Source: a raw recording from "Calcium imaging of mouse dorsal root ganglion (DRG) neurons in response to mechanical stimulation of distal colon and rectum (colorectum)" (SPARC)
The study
The authors image DRG (T12 to S1) still connected to the excised colorectum, apply mechanical and chemical stimuli to the colorectum, and ask which sensory neurons respond and where they lie.

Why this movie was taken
It is one of many recordings in a systematic survey, not chosen for what it shows, and may be uneventful. It shows the S1 DRG of a male mouse (17.2 weeks, saline group), live ex vivo, widefield. VGLUT2 sensory neurons express GCaMP6f (brighter when calcium rises); only a small share of a ganglion's neurons serve the colon. The stimulus, read from the file name, is mucosal shear: fluid flow along the colorectal lining (20-30 ml/min in the record). Onset times are not recorded. Top: fluorescence as deposited, reduced in size. Bottom: the same field, aligned, showing each spot's rise over baseline relative to its surroundings (black none, white 4%), lightly smoothed in space and time. It hides changes shared by the whole field; focus shifts, movement or debris can light it up, and rings or crescents are probably dust. 175 frames over about 35 s (timed from this mouse's other recordings), one in 12 kept, so brief events can be missed. Scale not recorded.

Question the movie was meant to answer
Do any neurons in this ganglion change their calcium signal during mucosal shear, and if so which, where and when?

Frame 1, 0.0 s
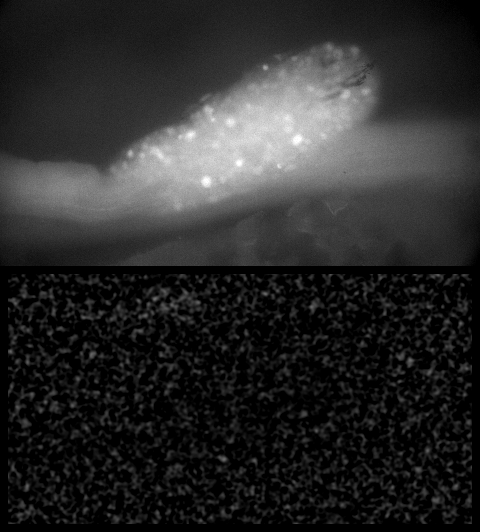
The S1 ganglion sits as a swelling on its nerve, packed with the cell bodies of sensory neurons whose axons run in the paler bundle continuing past both ends. Each neuron sends one branch to the periphery and one toward the spinal cord. From other work, colorectal afferents at sacral levels travel mainly in the pelvic nerve, and some mucosal endings fire when the lining is stroked or sheared, either directly through mechanically gated channels or possibly with help from epithelial enterochromaffin cells, which carry the force-gated channel Piezo2 (PMC10105732). Spikes that reach the soma open voltage-gated calcium channels. In a very similar colorectum-to-DRG preparation, GCaMP6f was fast enough to separate single spikes at up to about 4 per second (PMC6513768), so short bursts should rise and fall within a fraction of a second to a second. In that survey only about 8% of the colorectal afferents found lay in S1, so probably few of these cells serve the colon.

At present most somata show no identifiable response. A handful stand out against the diffuse glow of out-of-focus neurons and axons, but steady brightness could mean strong GCaMP6f expression, raised resting calcium or a damaged cell, not necessarily firing. One weak, soma-sized rise just inside the ganglion's margin with the nerve is the strongest in the ganglion, yet the first frame is noisy and it could be chance. Whether shear has begun is unknown.

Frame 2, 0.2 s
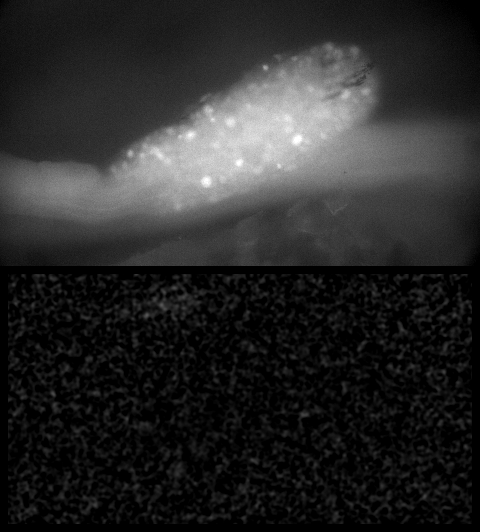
The sensory neurons of the S1 ganglion remain at their resting calcium level over this fifth of a second. The bright somata scattered through the ganglion and along its edge keep the same positions and much the same brightness, and none gains a compact, soma-sized rise in the change map. The one faint diffuse patch lies in the bath beyond the ganglion, where there are no cell bodies, and was already there in the previous frame, so it is probably drifting or out-of-focus material rather than neuronal firing.

GCaMP6f could begin to report a burst of spikes within this time, but a single spike or sparse firing might not rise above the noise in widefield. The quiet therefore argues only against a strong, synchronous burst in the visible neurons. It cannot show that colonic afferents ignore shear, since flow may not have started.

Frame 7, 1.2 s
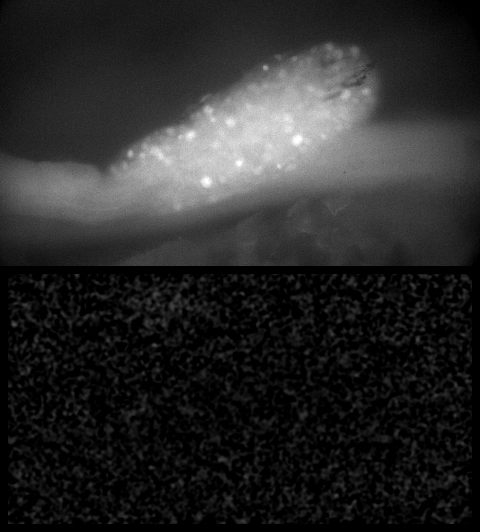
One small neuron in the S1 ganglion probably fires a short burst: its calcium climbs from 0.6 s, peaks near 0.8 s and is back in the noise by 1.2 s. The rise is compact, somewhat narrower than the brightest somata, and lies just inside the ganglion's margin with the nerve, beside but not on the brightest soma there. It is the place that was faintly raised in the first frame.

A few spikes admitting calcium through voltage-gated channels would produce such a rise. Its fall within about 0.4 s is quick but not out of reach for GCaMP6f, which followed single spikes at up to about 4 per second in a similar preparation (PMC6513768). The raw fluorescence at this spot rises by about 4% relative to its immediate surroundings, too little to notice by eye in the haze, and nothing beside it dims as a displaced bright soma would require. The other somata keep their resting level, so there is no shared recruitment, and one isolated burst cannot be tied to shear.

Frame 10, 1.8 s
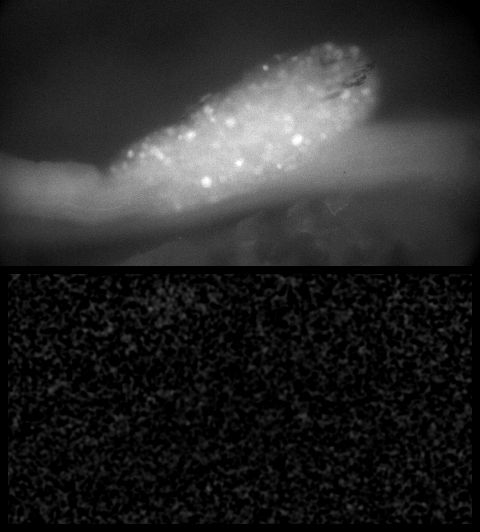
The S1 sensory neurons stay at resting calcium from 1.2 to 1.8 s, with no soma-sized rise holding its place in the change map from frame to frame. The bright somata keep their positions and roughly their brightness, so their glow still reads as a standing level of GCaMP6f or resting calcium rather than fresh firing.

The spot near the nerve margin that lit up around 0.8 s has not fired again. A neuron driven steadily by flow would probably spike repeatedly and hold its calcium up, so this silence favours an isolated burst or an artefact over sustained shear-evoked firing, without deciding between them. The faint diffuse patch persists over the bath beside the ganglion, where there are no somata to produce it. Sparse spiking, neurons deep in the ganglion, or shear that has not yet begun could all still explain the quiet.

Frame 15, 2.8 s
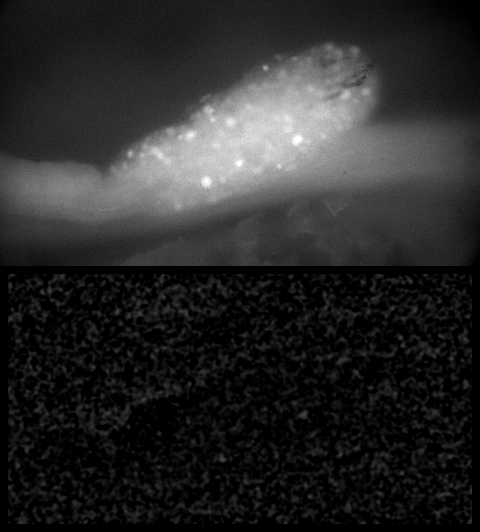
Something out of focus probably passes over the S1 ganglion here, casting a shadow that should not be read as falling calcium. At 2.8 s the tapered end and the nerve next to it darken together by about 3%, over an area some eight bright somata wide, for a single frame. A dimming that covers axons and somata alike, and comes and goes within about 0.4 s, cannot be neurons clearing calcium, and the tissue under it does not jump. The fainter line along the outer edge since about 2.2 s is separate: it fits a slow creep of the ganglion by a few hundredths of a soma's width, which lights up the boundary between bright tissue and dark bath.

A faint spot appears at 2.8 s where the small neuron beside the brightest soma rose earlier. That could be renewed firing beginning, but it is still close to the noise. No neuron shows a clear response.

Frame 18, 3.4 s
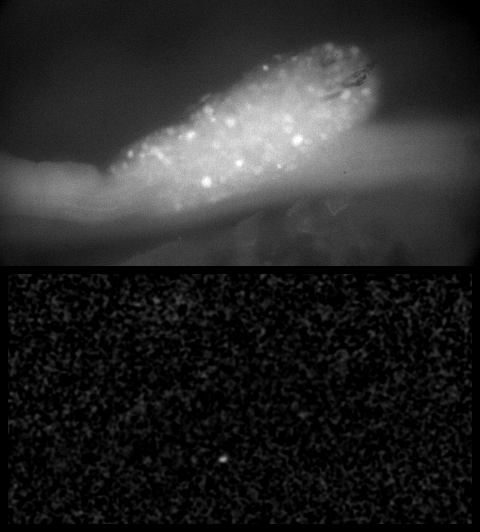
One small sensory neuron near the ganglion's margin with the nerve is now probably firing, its calcium building from a faint trace at 2.8 s to a compact, soma-sized peak at 3.4 s. It occupies the same place as the 0.8 s burst, and this recurrence strengthens the neuronal reading. A climb lasting over half a second fits several spikes, each adding calcium before the last load is cleared, although temporal smoothing may stretch the ramp.

Tissue movement explains this spot poorly: the ganglion creeps by less than a hundredth of a bright soma's width while it grows, and the bright soma beside it shows no matching dimming. The raw image shows no obvious switching-on, as expected of a rise of about 4% under widefield haze.

No other soma joins convincingly. One active cell would suit a sparse colonic input, but spontaneous firing is equally possible without a known flow onset.

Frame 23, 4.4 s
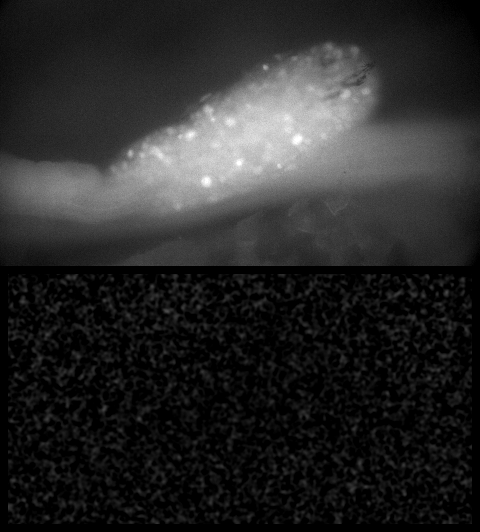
The small neuron near the ganglion's nerve margin stops firing, and a second cell beside it fires as it fades. The first cell's signal falls from 3.4 s and is lost by about 4.2 s, in place, as pumps and buffers would clear it after a brief burst. A second compact rise appears about one small cell width away, toward the brightest soma, at 3.6 s, is the stronger of the two at 3.8 s and is all that remains at 4.0 s.

A drifting particle would pass through the positions between, and a shifting bright soma would dim on one side. Here both spots are separate and fixed, neither has a dark partner, and the ganglion moves by only about a hundredth of a bright soma's width while one gives way to the other. Two neighbouring neurons firing in turn is therefore the better reading. A faint band along the tapered end's edge until about 3.8 s fits the slow creep of the whole ganglion.

By 4.4 s no soma shows a rise, so nothing resembles sustained recruitment by shear.

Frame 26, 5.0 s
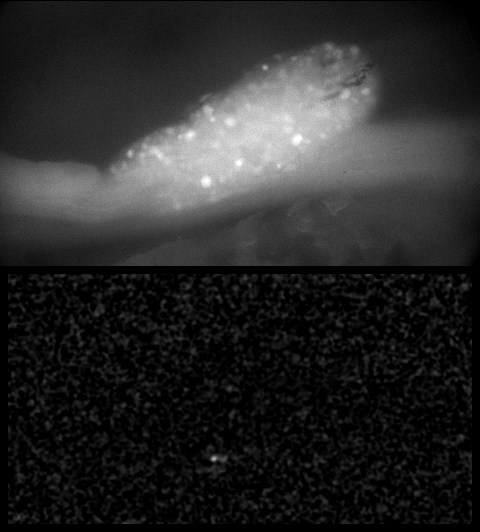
The ganglion is tugged, and the two small neurons beside the brightest soma fire directly afterwards. Between 4.2 and 4.6 s the whole ganglion jumps by a little under a tenth of a bright soma's width, after four seconds of slow creep the same way. Two other shear recordings from this dataset, one from this ganglion and one from another mouse, contain a similar jump between about 4.4 and 5.2 s, so it probably marks the start of flow pulling on the attached gut and nerve. Distension recordings of this ganglion also jump near 4.5 s, which fits a shared stimulus start.

The cell nearer the brightest soma is barely above noise at 4.6 s, bright by 4.8 s and strong at 5.0 s, when its neighbour starts to rise as well. Both stay in place and nothing beside them dims, so calcium following a few spikes explains them better than displacement. A weak streak along the edge of another very bright soma at 4.6 to 4.8 s is the sort of mark the jump would leave.

Firing so soon after the presumed onset could be evoked, but both cells had already fired before it. No other neuron rises convincingly.

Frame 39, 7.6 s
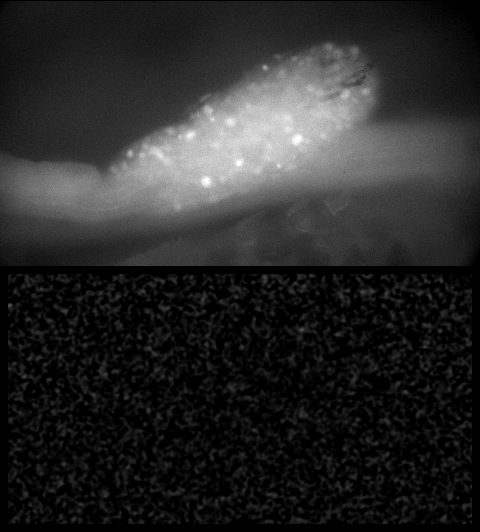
Two small neighbouring neurons beside the brightest soma near the nerve margin share the longest bout so far, from 4.8 s until at least 6.8 s. The cell nearer the bright soma peaks at about 5.0 and 6.2 s, the farther one at about 5.2, 6.0 and 6.6 s, and neither clears the noise by 7.2 s. Each returns to exactly its own place, about one small cell width from the other, and each gains 3 to 5% in raw fluorescence with no dimming beside it, so one patch of tissue rocking against the bright soma is unlikely. Peaks this close together suit GCaMP6f following separate short bursts.

The tapered end shows no edge band now, and the ganglion is steady after its jump at 4.5 s. No other soma joins in.

The bout follows that jump at once and lasts about two seconds, which could be a brief response to the start of flow. Both cells were already bursting before the jump, however, so ongoing spontaneous activity explains it about as well.

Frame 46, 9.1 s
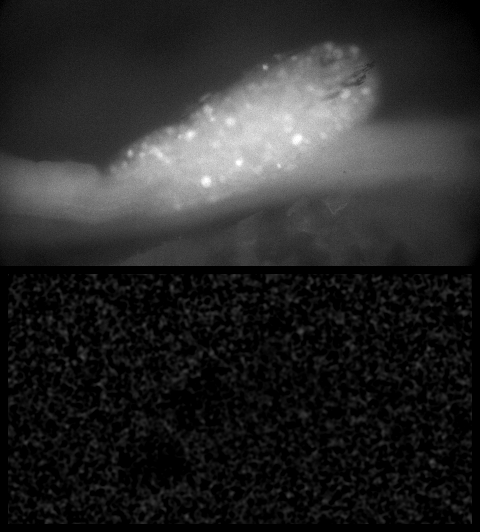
The S1 sensory neurons stay quiet from 7.6 to 9.1 s, and the late darkening is a shadow, not a fall in calcium. Neither of the two small neurons beside the brightest soma rises again, and no other soma brightens. Well over a second of silence there fits calcium cleared after a bout of spiking.

At 9.1 s a rounded area about five bright somata wide, over the nerve and ganglion margin near the tapered end, drops by about 2%. It is far wider than a soma, covers axons as well as cell bodies, and was absent from the raw fluorescence a fifth of a second before. Synchronised loss of neuronal calcium could not do this, and the ganglion itself does not move. Something out of focus crossing the light path is the likely cause, as at 2.8 s.

If flow began near 4.5 s, it is not holding any visible neuron active now.

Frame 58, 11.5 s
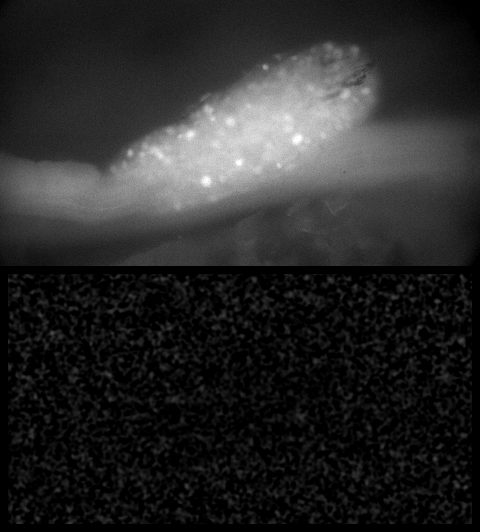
The S1 sensory neurons remain almost entirely quiet from 9.1 to 11.5 s, while an out-of-focus object finishes drifting over the ganglion. Its rounded shadow sits on the nerve margin near the tapered end at 9.1 s, on the middle of the outer half at 9.3 s, and at the outer edge toward the blunt end at 9.5 s, where it darkens the bright tissue but brightens the dark bath beside it. It travels seven to twelve bright-soma widths in each fifth of a second and is gone by 9.7 s. No calcium wave in separate, unconnected somata moves like that, and the ganglion holds its position throughout, so a flex of the tissue is not needed.

The two small neurons beside the brightest soma have been silent for about four seconds, apart from a faint flicker of the farther one near 10.1 s and again at 11.1 to 11.3 s, barely above noise. Whatever drove their earlier bout was not sustained.

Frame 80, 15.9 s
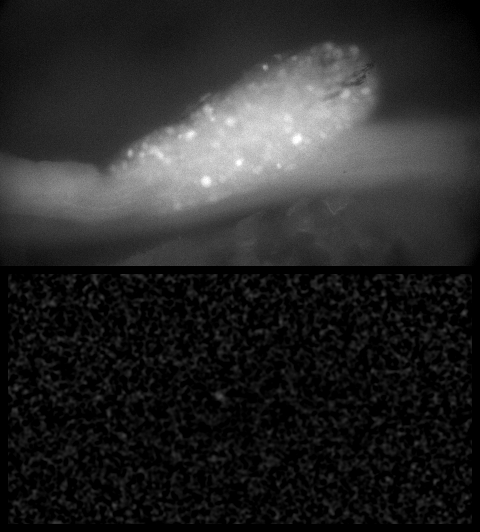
A different sensory neuron, in the middle of the S1 ganglion, fires here for the first time, and the small neurons near the nerve margin fire around it. The mid-ganglion cell's calcium is in the noise at 13.7 s, reaches a first peak at 14.3 s, dips, reaches a larger one at 15.1 to 15.3 s and is fading by 15.9 s. Two bursts a second apart, each loading calcium through voltage-gated channels before pumps clear it, would give this course. The raw fluorescence rises about 4% in one fixed place, with no dimming beside it and no jump of the ganglion, so firing is the best explanation. The active spot lies just beside a moderately bright soma, so a dim or deeper neuron is likely.

Of the pair near the nerve margin, the farther cell rises weakly at 12.5 s and strongly at 14.1 s, as the mid-ganglion cell starts, and the nearer cell at 15.3 to 15.7 s, as it fades. The three may share a drive or coincide by chance.

The mid-ganglion cell is the better candidate for shear, having been silent until well after the presumed flow start near 4.5 s. A delay of nearly ten seconds argues against a simple, direct response, so spontaneous firing remains possible.

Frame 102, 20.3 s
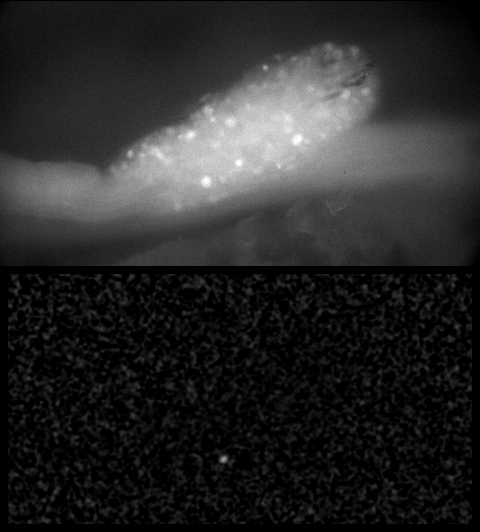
The farther of the two small neurons beside the brightest soma carries most of the activity now, firing intermittent bursts while its neighbour stays silent. It is bright at 16.5 to 16.7 s and lost in the noise by 17.3 s, returns as a faint trace between 18.1 and 19.5 s, then climbs to a clear peak at 20.1 s, still high at 20.3 s. Both peaks arise in the same place and raise the raw fluorescence by about 4%, without dimming beside them, as a fixed soma should. A short burst cleared within about half a second is plausible for GCaMP6f, and the later climb could be sparse spiking that quickens.

The mid-ganglion neuron fades to baseline by about 16.7 s and stays there, completing its double transient within about three seconds. The cells overlapped at 14 to 15.5 s but go separate ways here, which suits independent firing better than one shared drive from shear.

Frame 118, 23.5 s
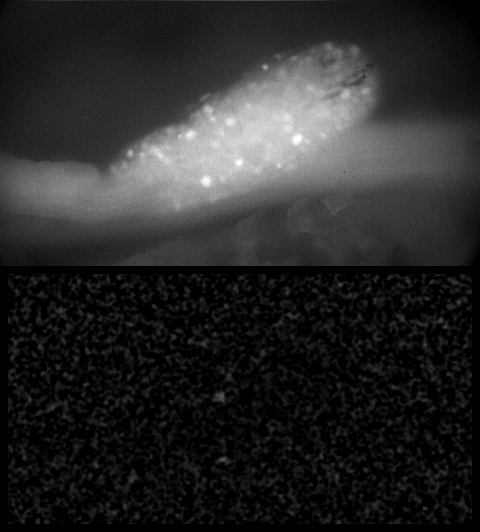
The farther of the small neurons beside the brightest soma fires in separate short bursts, and the mid-ganglion neuron starts again. The first cell's calcium falls into the noise by 20.9 s, then peaks at 21.7, 22.3 and 23.1 s and is fading by 23.5 s. GCaMP6f can follow brief bursts at this spacing, and each rise returns to the same place, adding about 4 to 6% in raw fluorescence with no movement of the ganglion. At 22.5 s a weak companion spot appears farther from the brightest soma and does not last; a third cell or noise could produce it.

In the middle of the ganglion, the neuron beside a moderately bright soma rises abruptly at 23.1 s, peaks by 23.3 s and is already falling at 23.5 s. It occupies the place that fired around 15 s, so it is most likely the same cell.

Bursts in two cells eight or nine seconds after the last coincidence could reflect slow mechanical events in the gut as well as chance. Most visible somata remain at rest.

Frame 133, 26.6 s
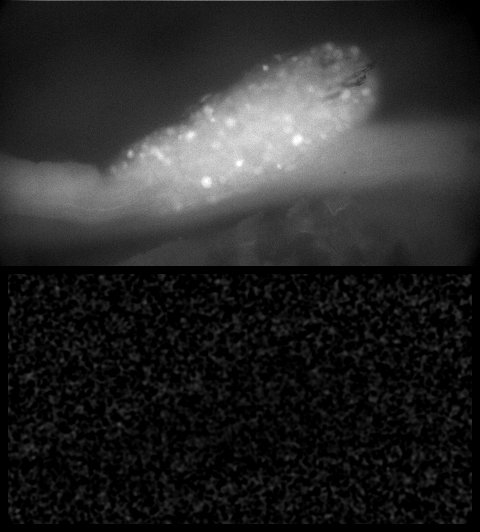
The mid-ganglion neuron fires a second, larger burst one second after the first. Its calcium dips at 23.7 s, climbs to a compact peak at 24.3 s, is about half that by 24.9 s and returns to the noise around 25.7 s. A rise over roughly half a second, then a fall within about a second, suits spike-driven calcium entry followed by clearance. The place is that of the transients around 15 s, which were also two bursts a second apart, so one dim or deeper cell is repeating the pattern about nine seconds later. The ganglion holds still during the rise.

The farther of the small neurons near the nerve margin gives one brief burst at about 24.5 s and only a trace near 25.9 s; its neighbour stays silent.

Between 26.4 and 26.6 s the whole ganglion jumps again by about a twentieth of a bright soma's width, opposite to its jump near 4.5 s. The other two shear recordings with a clear early jump also spring back about 22 s after it, so flow probably stops here. If so, all these bursts from 4.8 s onward fell within the flow, yet none was sustained through it.

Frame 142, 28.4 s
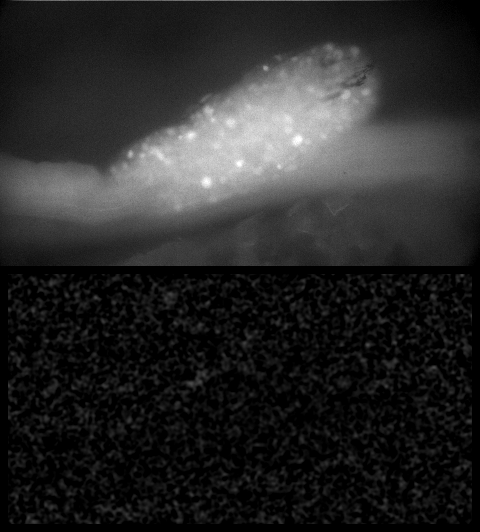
The S1 ganglion keeps moving from 26.6 to 28.4 s, rather than its neurons firing. After its jump at 26.5 s it creeps further the same way. A faint, continuous line follows its outer margin at 27.0 to 27.4 s, then shortens to an elongated patch at one stretch, clearest at 28.2 and 28.4 s. Independent neurons would light up as separate round somata, whereas displaced bright tissue against dark bath traces its edge.

From about 27.6 s the whole field also dims by roughly 2%, bath included, while detail in the ganglion sharpens slightly. A fall shared by cell-free bath is not calcium; a focus or level change, as might follow fluid draining or a tug relaxing, fits better. It is one more sign that flow has probably ended.

The mid-ganglion neuron stays in the noise and the cells near the nerve margin give at most a faint flicker near 28.0 s. Motion larger than anything during their earlier bursts therefore does not reproduce them, which supports a neuronal origin for those rises.

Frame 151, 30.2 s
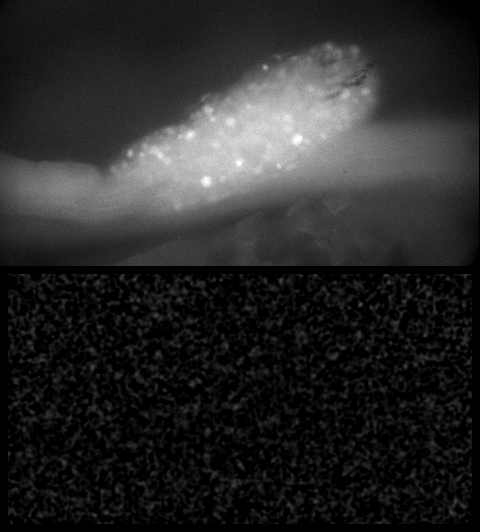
The S1 sensory neurons stay near resting calcium from 28.4 to 30.2 s, while the ganglion's movement runs its course. The dimming of the whole field deepens to about 3% near 28.7 s and largely recovers by 30 s, and it is as strong in the cell-free bath as in the ganglion, so it reports focus or light level rather than calcium. The elongated patch at the outer margin weakens by 28.6 s and gives way at 29.0 to 29.4 s to a faint, broken line along that margin, gone by about 29.8 s. A firing neuron would dim in place as pumps cleared its calcium, so a patch that merges into an edge favours displacement.

The mid-ganglion neuron is silent, and the farther of the small neurons near the nerve margin gives one weak flicker at 28.6 s. If flow stopped near 26.5 s, the drop in these bursts could mean that flow had helped to sustain them, but intermittent cells pause by chance, and the slight change of focus could also hide weak rises.

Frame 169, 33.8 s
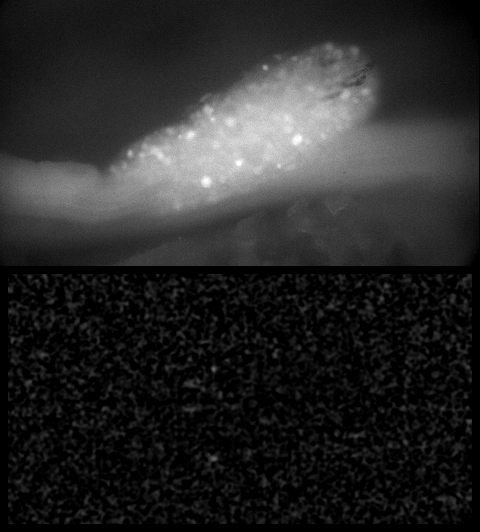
The mid-ganglion neuron fires again. Its calcium is in the noise at 33.0 s, peaks at 33.2 to 33.4 s and is back near baseline by 33.8 s, in the same place beside a moderately bright soma as around 15 and 24 s. The raw fluorescence rises by about 3.5% with no dimming beside it. This single burst comes about nine to ten seconds after the last pair and roughly seven seconds after flow probably stopped, which weakens any simple link between this cell and shear.

The outer margin is different. Two touching spots beside a bright marginal soma appear at 32.0 s, are clearest near 32.2 to 32.6 s and linger, with another point on the edge by 33.8 s. At the same time thin crescents lie along one side of two bright somata deeper in the ganglion. Such one-sided crescents mark bright tissue slightly out of register, and the marginal spots come and go with the ganglion's displacement, so movement is their likelier cause.

At 33.8 s a compact rise also appears beside the brightest soma, at the nearer cell of the pair, which last fired near 15.5 s.

No sustained recruitment is visible.

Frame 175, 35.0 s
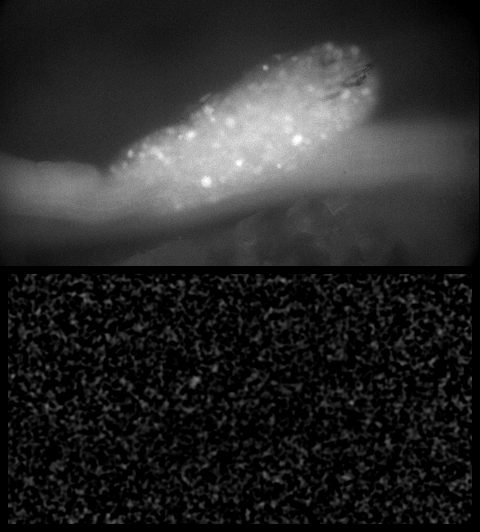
The nearer of the two small neurons beside the brightest soma gives one last short burst. Its calcium is raised at 33.8 and 34.0 s, weak by 34.2 s and in the noise by 34.6 s, a brief rise and fall in place that follows the mid-ganglion burst by about half a second, as it did near 15.5 s. Two such sequences are too few to show a link.

The stretch of outer margin that flickered earlier brightens again. A loose, elongated patch at 34.6 s tightens into a roughly soma-sized spot by 35.0 s, while crescents again lie beside two bright somata. Slight displacement of bright tissue is the likelier cause; the last frame is noisier, and the recording ends before any decay could decide.

Overall, three small or dim neurons fire intermittently in the S1 ganglion: a neighbouring pair near the nerve margin and one in the middle. None is sustained through the probable flow, the pair was active before it began, and two of the three fire once more after it probably ended. Spontaneous or intrinsic bursting is at least as good an explanation as shear, and weak or deep responders could be missed.

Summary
The S1 ganglion houses sensory neuron somata. When spikes reach a soma, calcium enters through voltage-gated channels and GCaMP6f brightens, then fades as pumps and buffers clear the load. Few of these cells probably serve the colon, where shear could open mechanically gated channels in mucosal endings.

Most visible neurons stayed at rest for 35 s, but three fired intermittent short bursts, each raising local fluorescence by 3 to 6% in one fixed place. Two are small neighbours beside the brightest soma near the nerve margin. The farther from that soma fired most, near 0.8, 3.4, 5.0–6.8, 14.1, 16.7, 20.1, 21.7, 22.3, 23.1 and 24.5 s; the nearer fired near 3.8, 5.0, 6.2, 15.5 and 33.9 s. The third, in mid-ganglion, fired in pairs of bursts at 14.3 and 15.3 s and at 23.3 and 24.3 s, then once at 33.3 s.

The dark patches at 2.8 and 9.1–9.5 s were shadows of passing out-of-focus objects. The ganglion jumped slightly at 4.2–4.6 s and back at 26.5 s, then the whole field, bath included, dimmed by about 3% near 28.7 s. Outer-margin flickers after 27 s were probably movement.

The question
Yes, three neurons changed their calcium, but none can be firmly tied to shear. The paired jumps, about 22 s apart, recur at similar times in another shear recording of this ganglion and in one from another mouse, so flow probably ran from about 4.5 to 26.5 s; this is an inference, and one other shear recording showed no such clear pair. The nerve-margin pair was active before that window. The mid-ganglion cell began about ten seconds into it and fired again about seven seconds after it. No rise was sustained or shared across the ganglion.

All three cells also burst in two recordings of this ganglion labelled probable distension, so their firing is not specific to shear. Weak or deep responders, brief events between kept frames, and changes shared by the whole ganglion could be missed.

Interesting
1. The mid-ganglion neuron is silent for about the first 11 s of all four recordings examined from this ganglion, two with shear and two with probable distension, and its rises in distension are the stronger and longer. It may be a distension-sensitive colonic afferent that shear recruits only weakly; an earlier survey of S1 found mucosal and muscular afferents but none responding to both stimuli (PMC6513768), so this needs care. Confidence is moderate that the silence recurs, low on its meaning. Repeated, timed pressure steps and flow pulses, with unstimulated controls, would test it.

2. The farther nerve-margin cell was above noise for 48% of the time before the probable flow, 43% during it and 7% after it. In the other shear recording of this ganglion the figures are 35, 51 and 9%. Ongoing bursting that falls away after flow could mean that flow helps to sustain it, or that the tissue shifts out of focus. Confidence in the drop is moderate, in a cause low. Long recordings before and after flow, with a nerve block by lidocaine, which silenced spontaneous firing in another DRG study (PMC11017743), would separate intrinsic from afferent activity.

3. The two nerve-margin neighbours mostly fire separately, with almost no correlation, although they overlap at 5.0–6.8 s. This argues against strong coupling between them. Confidence is moderate at this frame rate; the full-rate recording could reveal shared spikes.

